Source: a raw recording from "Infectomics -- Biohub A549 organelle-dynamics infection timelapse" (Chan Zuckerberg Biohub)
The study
The archive images live A549 human lung adenocarcinoma cells carrying fluorescent reporters on Mantis, a correlative label-free and light-sheet microscope, uninfected or infected with Zika or dengue virus. With this marker there are 45 dengue fields (five wells) and 9 uninfected fields (one well). Fields of one well can overlap, so they are not independent replicates.

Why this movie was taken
It is one of the dengue fields (MOI 5), not chosen for what it shows. Left panel: fluorescence, green = SEC61B (endoplasmic reticulum), magenta = pAL40 (viral infection reporter). The record does not explain pAL40; from general knowledge, flavivirus sensors of this kind are anchored in the endoplasmic reticulum and move into the nucleus once cut by the viral protease. Right panel: label-free phase of the same field, one plane. 67 frames, 30 min apart, 3 to 36 h after infection (taking the archive's 'hours post perturbation' as the first frame); 0.227 µm per pixel. Fluorescence is a projection that may not span the cells' whole depth, shown at gamma 0.7 with fixed contrast; the brightest parts can saturate. Bleaching, drift and focus are uncorrected.

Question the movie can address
Do the distribution and brightness of the infection reporter and ER marker, and the cells' shape and number, change over time, and do cells differ?

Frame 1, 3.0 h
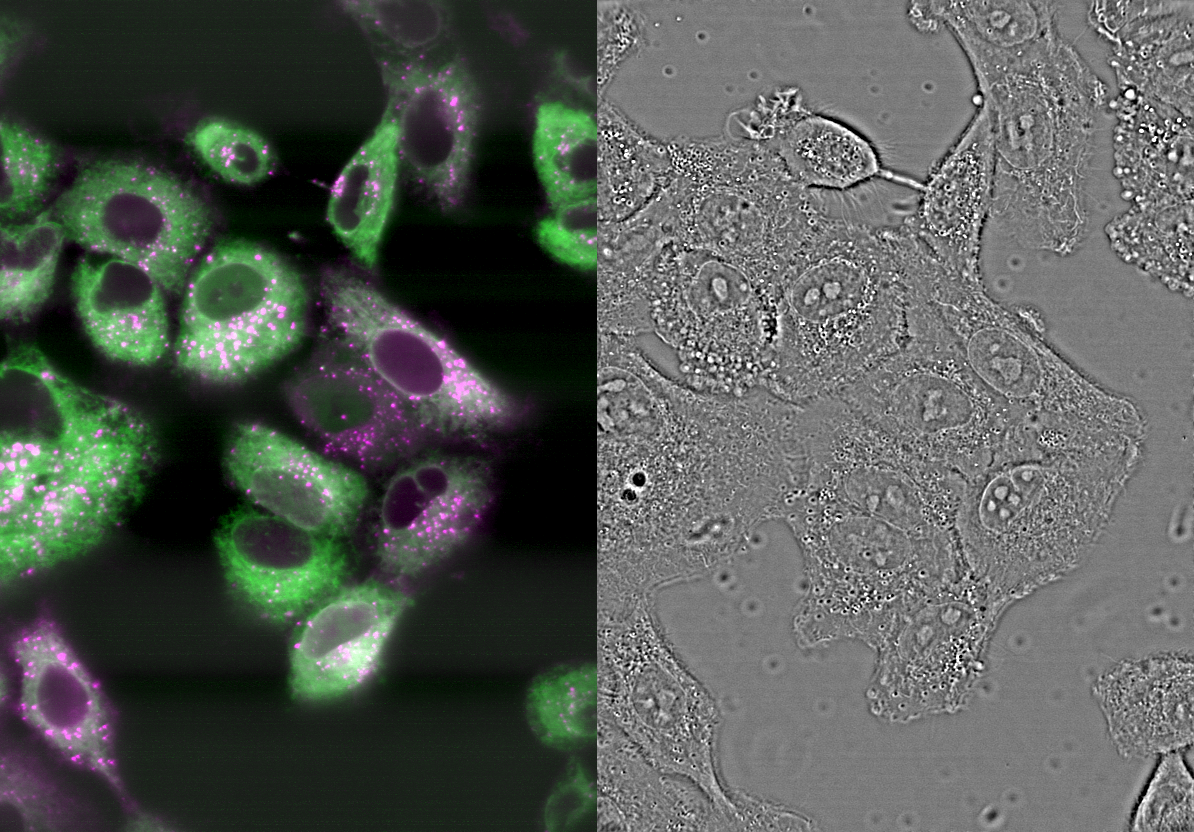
These A549 lung carcinoma cells are being filmed at the start of a dengue infection whose main workshop is the endoplasmic reticulum (ER). SEC61B belongs to the translocon, the channel through which nascent proteins enter the ER. In other work, dengue genomes are translated there into a polyprotein, partly cut by the viral NS2B-NS3 protease, and copied in pockets of remodelled ER membrane. If pAL40 is a typical protease sensor, cleavage should release it to the nucleus, so the movie tests when, and in which cells, that happens and what becomes of ER and cell shape.

At 3 h the cells look largely healthy: they lie flat in cohesive islands, with clear nucleoli and granular cytoplasm in phase. SEC61B fills a cytoplasmic network and rims many nuclei, but its level varies widely between neighbours. pAL40 sits mostly in cytoplasmic puncta, often clustered beside the nucleus; these may be aggregates or lysosomal deposits rather than ER. Several nuclei already carry a weak, diffuse pAL40 signal, which is probably baseline leakage, since little protease is expected this early. One cell has a lobed nucleus, and another is small and contracted, tethered to its neighbour by a thin strand. Nothing here yet shows who is infected.

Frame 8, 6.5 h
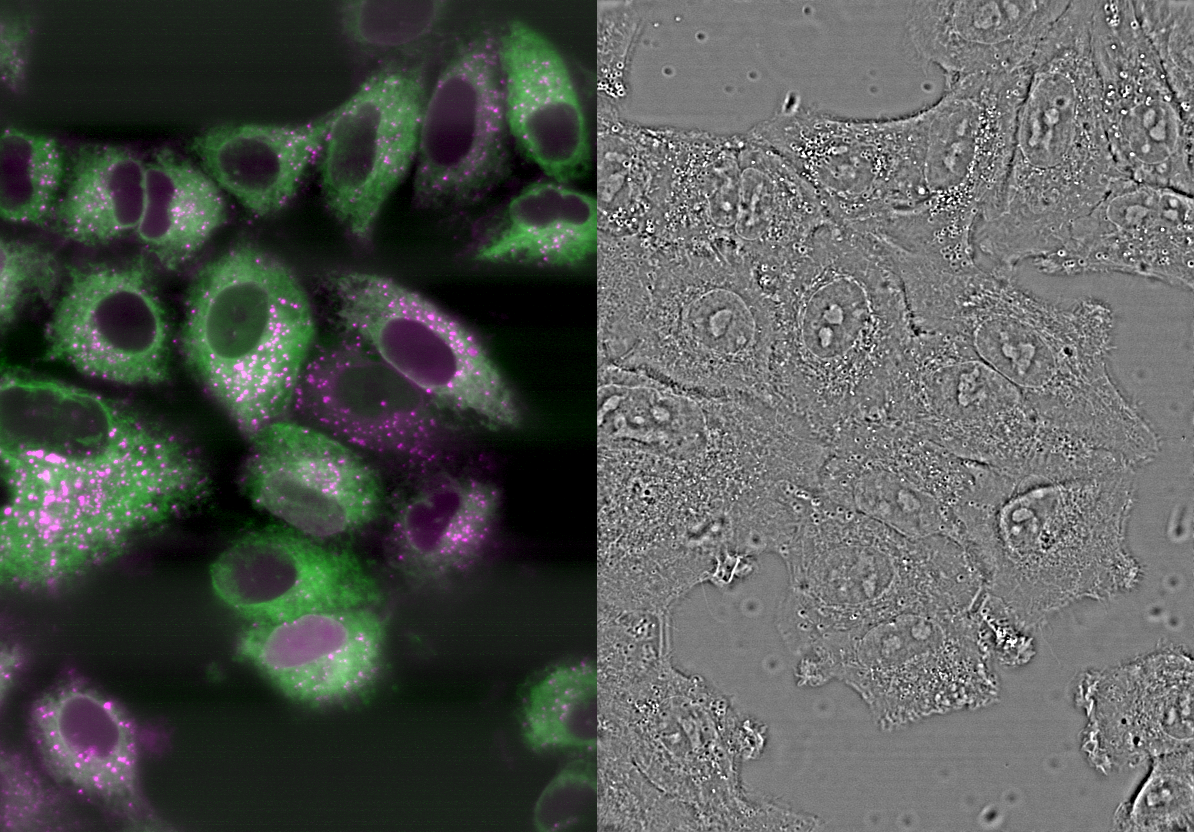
Most cells are still behaving like an ordinary growing A549 culture, with one completing a division. A flat cell at the island's upper edge has rounded up by 4 h, with SEC61B excluded from an irregular central region, probably condensed chromosomes after nuclear envelope breakdown. By 4.5 h it is two daughters, each inheriting ER and pAL40 puncta; they then flatten, and SEC61B outlines their indented, dim nuclei lying side by side. Early infection, if present in this cell, did not block mitosis.

The contracted cell from 3 h has spread and joined its neighbours, so its shape was transient, probably motility or recovery from rounding rather than viral damage.

pAL40 shows no general move into nuclei: puncta dominate and most nuclei stay dim. The exception is the cell at the island's lower edge, whose nuclear pAL40 becomes more distinct. Protease cleavage is possible, but that nucleus was already bright at 3 h and the overlying ER has shifted, so it is only a candidate.

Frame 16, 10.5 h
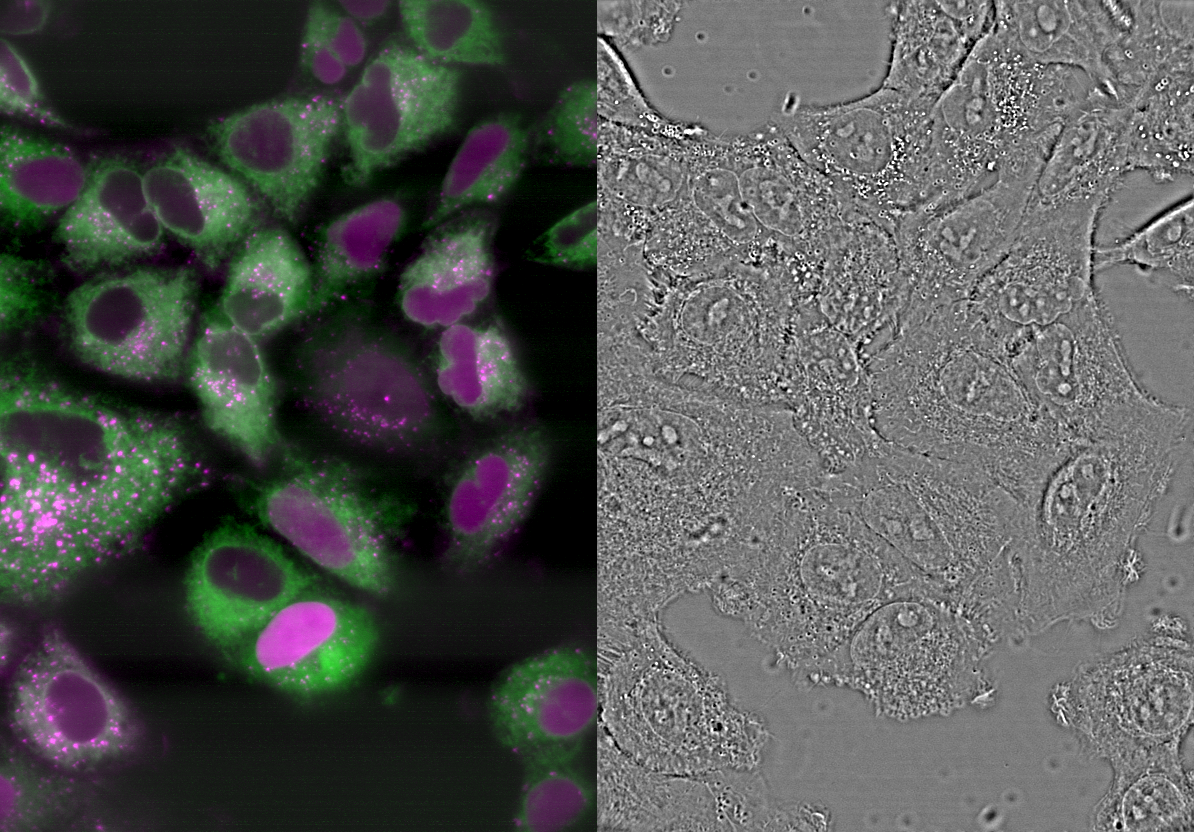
PAL40 is now accumulating inside many nuclei, the first pattern that fits widespread release by dengue protease; a similar ER-anchored sensor begins entering nuclei about 8 h after dengue infection (PMC9640912). The lower-edge cell leads: its nuclear signal climbs steadily from 6.5 h, becoming intense by 10.5 h while its cytoplasmic puncta become sparse. This strengthens it as a candidate for infection. Its neighbour in the island and the cell with the notched nucleus follow more weakly, without dividing, whereas the large cell at the left keeps its puncta and a dim nucleus. Such differences could reflect when infection took hold, or how much reporter each cell makes.

At least three cells also divide. Mitosis opens the nuclear envelope, so it could redistribute reporter without cleavage. Two daughter pairs, seen by 8.5 h and 9.5 h, soon have pAL40-filled nuclei, but their mothers' nuclei already carried signal; the third pair, separating by 10 h, still has dim nuclei at 10.5 h. Division alone therefore does not explain the rise. The brightest cell remains spread with a visible nucleolus, so reporter entry precedes any obvious damage.

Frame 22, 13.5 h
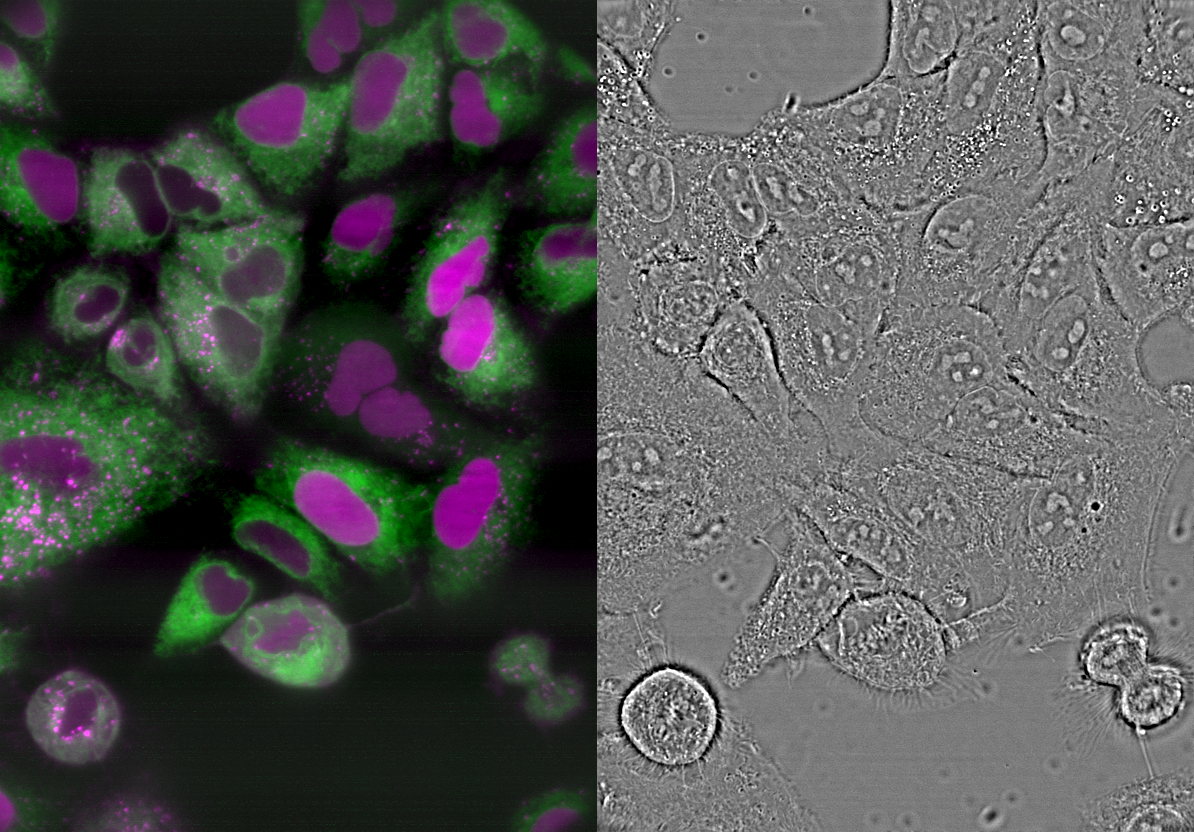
PAL40 keeps building up in nuclei, now most steeply in the adjoining lobed-nucleus cells at the right of the island. Between 10.5 and 13.5 h their nuclei fill out and become intense as their cytoplasmic puncta thin, without another division. The large left cell joins them: its nuclear pAL40 more than doubles without dividing, although its puncta remain abundant. Nuclei in uninfected wells do not fill this way, which fits release by viral protease. Puncta thin in uninfected cells too, however, so their loss alone is not a sign of cleavage. The two notched-nucleus cells at the upper left, sisters from the 4 h division, stay dim.

Mitosis is also frequent, so infection has not stopped the cycle. The weak-SEC61B central cell contracts at 11 h with pAL40 spread through it; by 12 h both daughter nuclei have regained signal, probably by re-importing soluble reporter. The cell beside the large left cell rounds at 13 h and is two daughters by 13.5 h. The brightest cell's neighbour divides by 13 h, yet its daughters' nuclei stay comparatively dim.

The brightest cell itself changes abruptly at 13.5 h: it contracts, leaving retraction fibres, and its nuclear pAL40 spills into the cytoplasm. That suggests nuclear envelope breakdown on entering mitosis, but early death could look similar.

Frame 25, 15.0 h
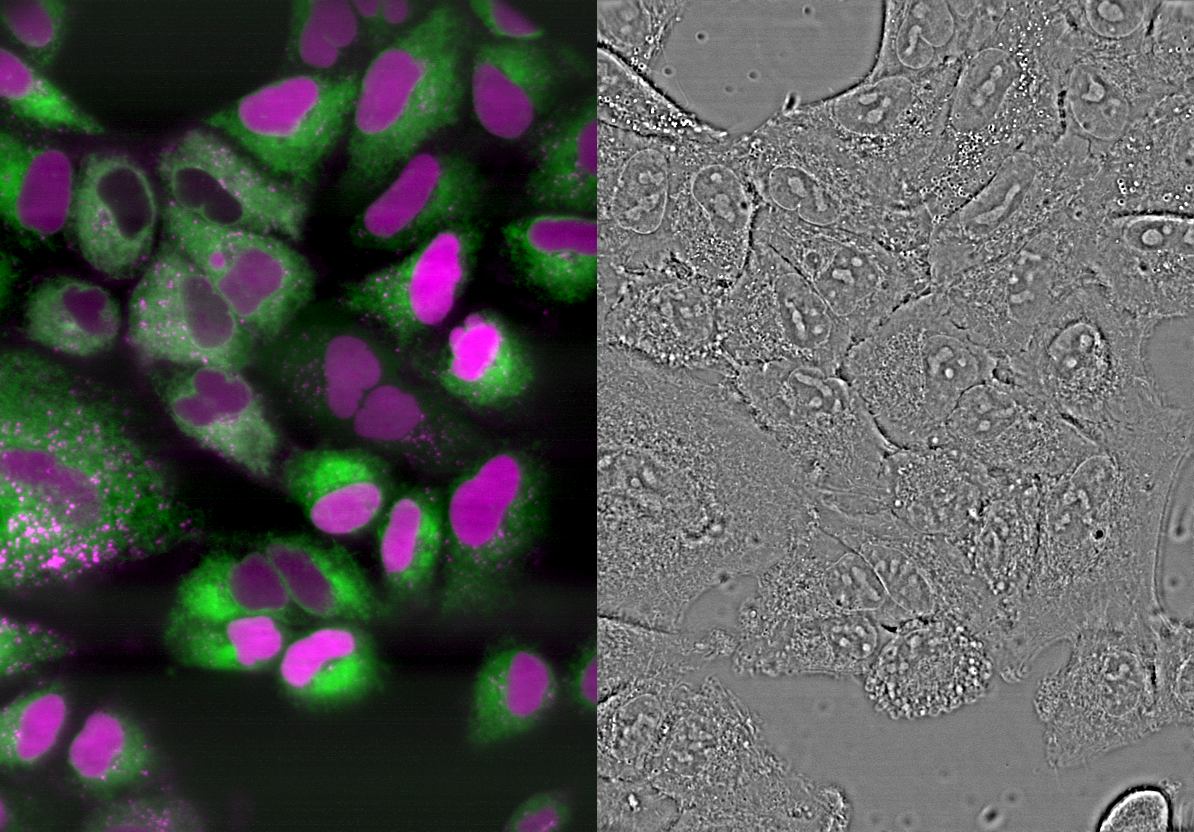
The brightest cell was entering mitosis rather than dying: by 14 h it has become two daughters, whose nuclei hold intense pAL40. Its neighbour just inside the island then repeats the sequence. At 14 h pAL40 leaves the nucleus and spreads through the cell while SEC61B becomes irregular. At 14.5 h two contracted daughters carry mostly diffuse reporter, and by 15 h both nuclei have refilled. Re-entry that fast suggests reporter that is already soluble being re-imported through rebuilt nuclear envelopes. Small daughter nuclei may also concentrate it, so their brightness need not mean new cleavage. The rounded cell at the lower left also divides.

The adjacent dim pair has divided too, yet stays dim, so reporter load differs between lineages, perhaps through infection timing or expression.

One of the intense lobed-nucleus cells contracts, and its nucleus becomes more compact and knobbly. This could be early damage, though its envelope still retains pAL40. One new edge daughter has a coarse, beaded surface, perhaps only post-mitotic.

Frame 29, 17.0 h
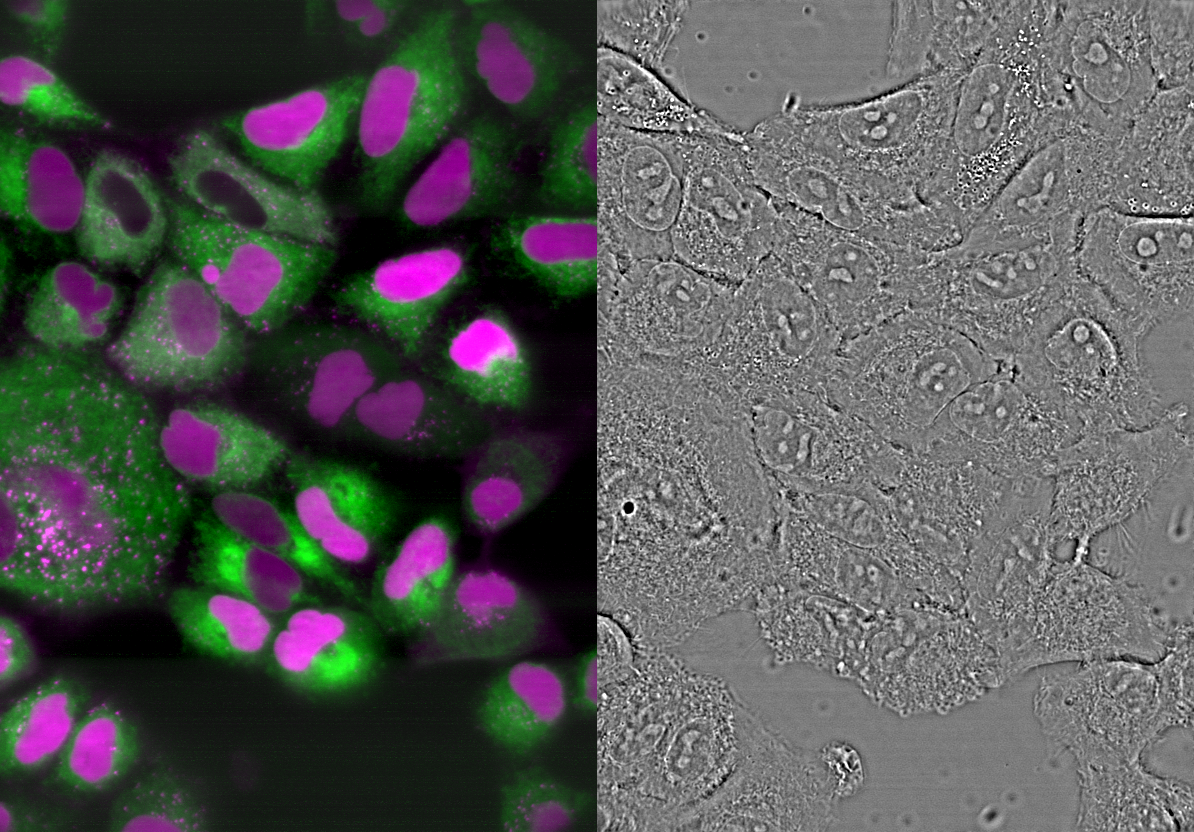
Infection has not stopped the cell cycle even in cells with strongly pAL40-positive nuclei. The large cell at the island's right edge keeps its reporter nuclear until 16 h. By 16.5 h it has contracted to a tapered shape, with pAL40 flooding the cytoplasm but excluded from a central region, where phase shows what is probably a chromosome plate. By 17 h two daughters, still joined by a thin bridge, have refilled nuclei. This again points to re-import of soluble reporter.

Mitosis is not required for entry, though. The large left cell has kept filling its nucleus since 12 h without dividing, reaching about five times its 9.5 h level by 16.5 h, while many puncta remain. The notched-nucleus cell beside it also gains nuclear pAL40, but it is a daughter of the 13-13.5 h division, so there the two effects cannot be separated.

SEC61B gathers into a bright patch beside the curved nuclei of the recent daughters and the compact lobed-nucleus cell. This could be viral ER remodelling, but post-mitotic or contracted shape could explain it. The compact cell retains pAL40 and visible nucleoli, so death is not evident. The beaded edge daughter has flattened, favouring a post-mitotic explanation for its surface.

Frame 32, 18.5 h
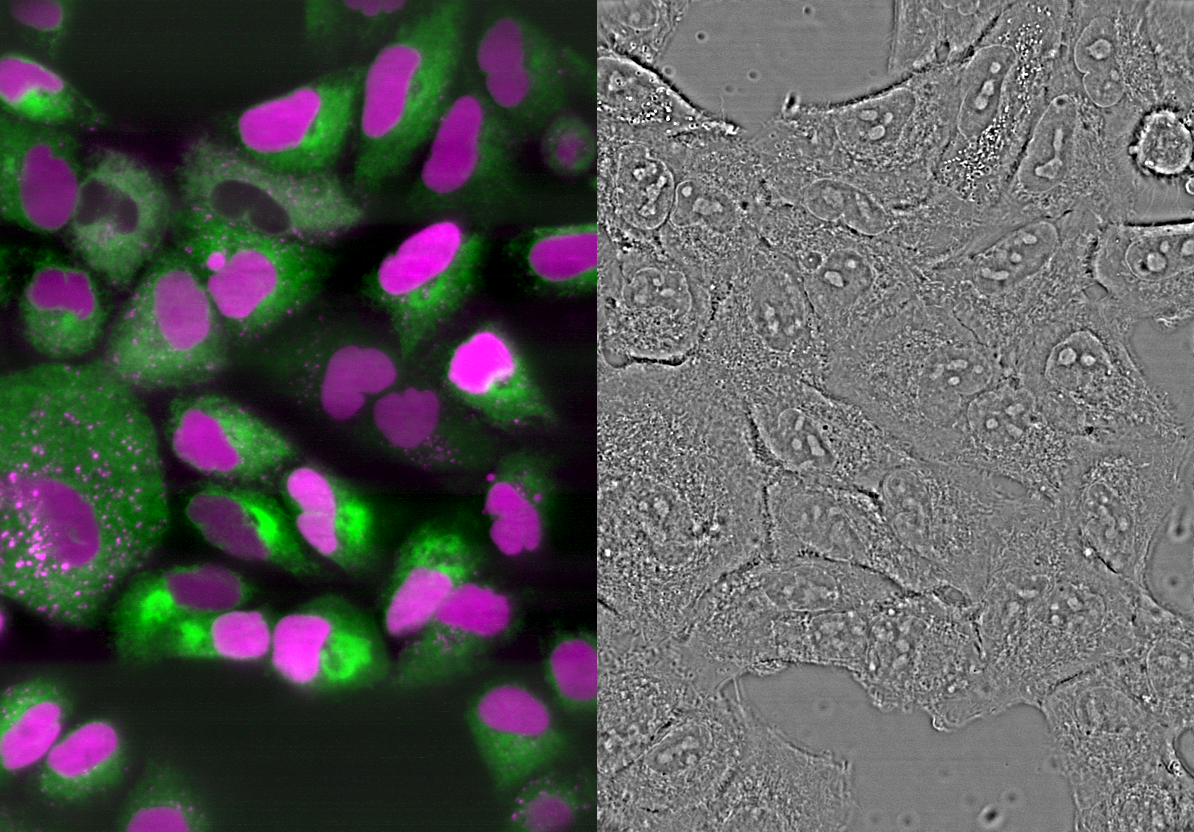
PAL40 is now shifting from cytoplasm to nucleus without division in a cell beside the two dark-nucleus cells. Its cytoplasm loses the diffuse pAL40 that overlapped SEC61B, while its nucleus becomes more distinct. This is the exchange expected if a protease frees ER-bound reporter. The two dark-nucleus cells, sisters from the 4 h division, still exclude pAL40 from their nuclei and serve as an informal contrast, though their infection status is unknown.

At the right edge, the daughters lose their bridge by 17.5 h and flatten. Their nuclei enlarge and stay filled with pAL40; small positive bodies beside one nucleus may be micronuclei.

SEC61B remains in dense patches beside nuclei at the island's lower edge, including in the dim pair, hours after division and while cells are spread. That makes post-mitotic shape alone less convincing. The patches do not scale with nuclear pAL40 among positive cells, yet the two dark-nucleus cells lack them. They may be ER remodelling from infection or simply crowded membrane.

A cell rounds up by 18 h at the upper right; mitosis or death cannot yet be distinguished.

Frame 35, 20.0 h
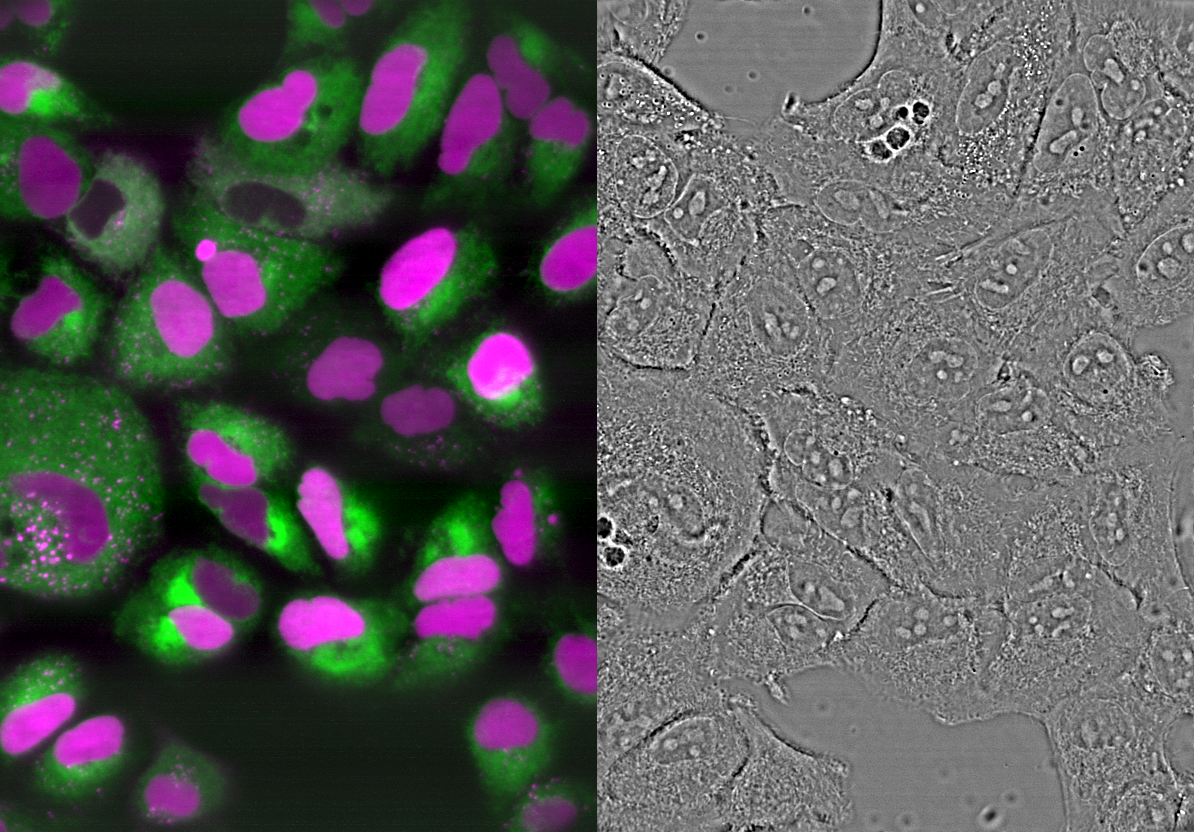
A cell lying next to the two dark-nucleus cells continues to move pAL40 into its nucleus without dividing: the diffuse cytoplasmic signal overlapping SEC61B fades while the nucleus strengthens, to more than twice its 17 h level by 20 h. The dark-nucleus cells still exclude it. This steady transfer over hours fits gradual proteolytic release better than mitotic mixing, though protease activity is not measured directly.

The cell rounded at 18.5 h survives, respreading by 19 h with a pAL40-positive nucleus; division is likely, but no sister is clearly seen. At the lower border another cell rounds with diffuse pAL40 at 19.5 h, then flattens with a refilled nucleus by 20 h, probably mitosis with the sister out of view.

Refractile vesicles appear from 19.5 h in an upper cell and the large left cell. In the upper cell they exclude SEC61B and its nucleus is newly indented beside them. They could be vacuoles from macropinocytosis, engulfed debris or virus-induced stress.

The perinuclear SEC61B patches persist in pAL40-positive cells, dim as well as bright, and remain absent from the two dark-nucleus cells.

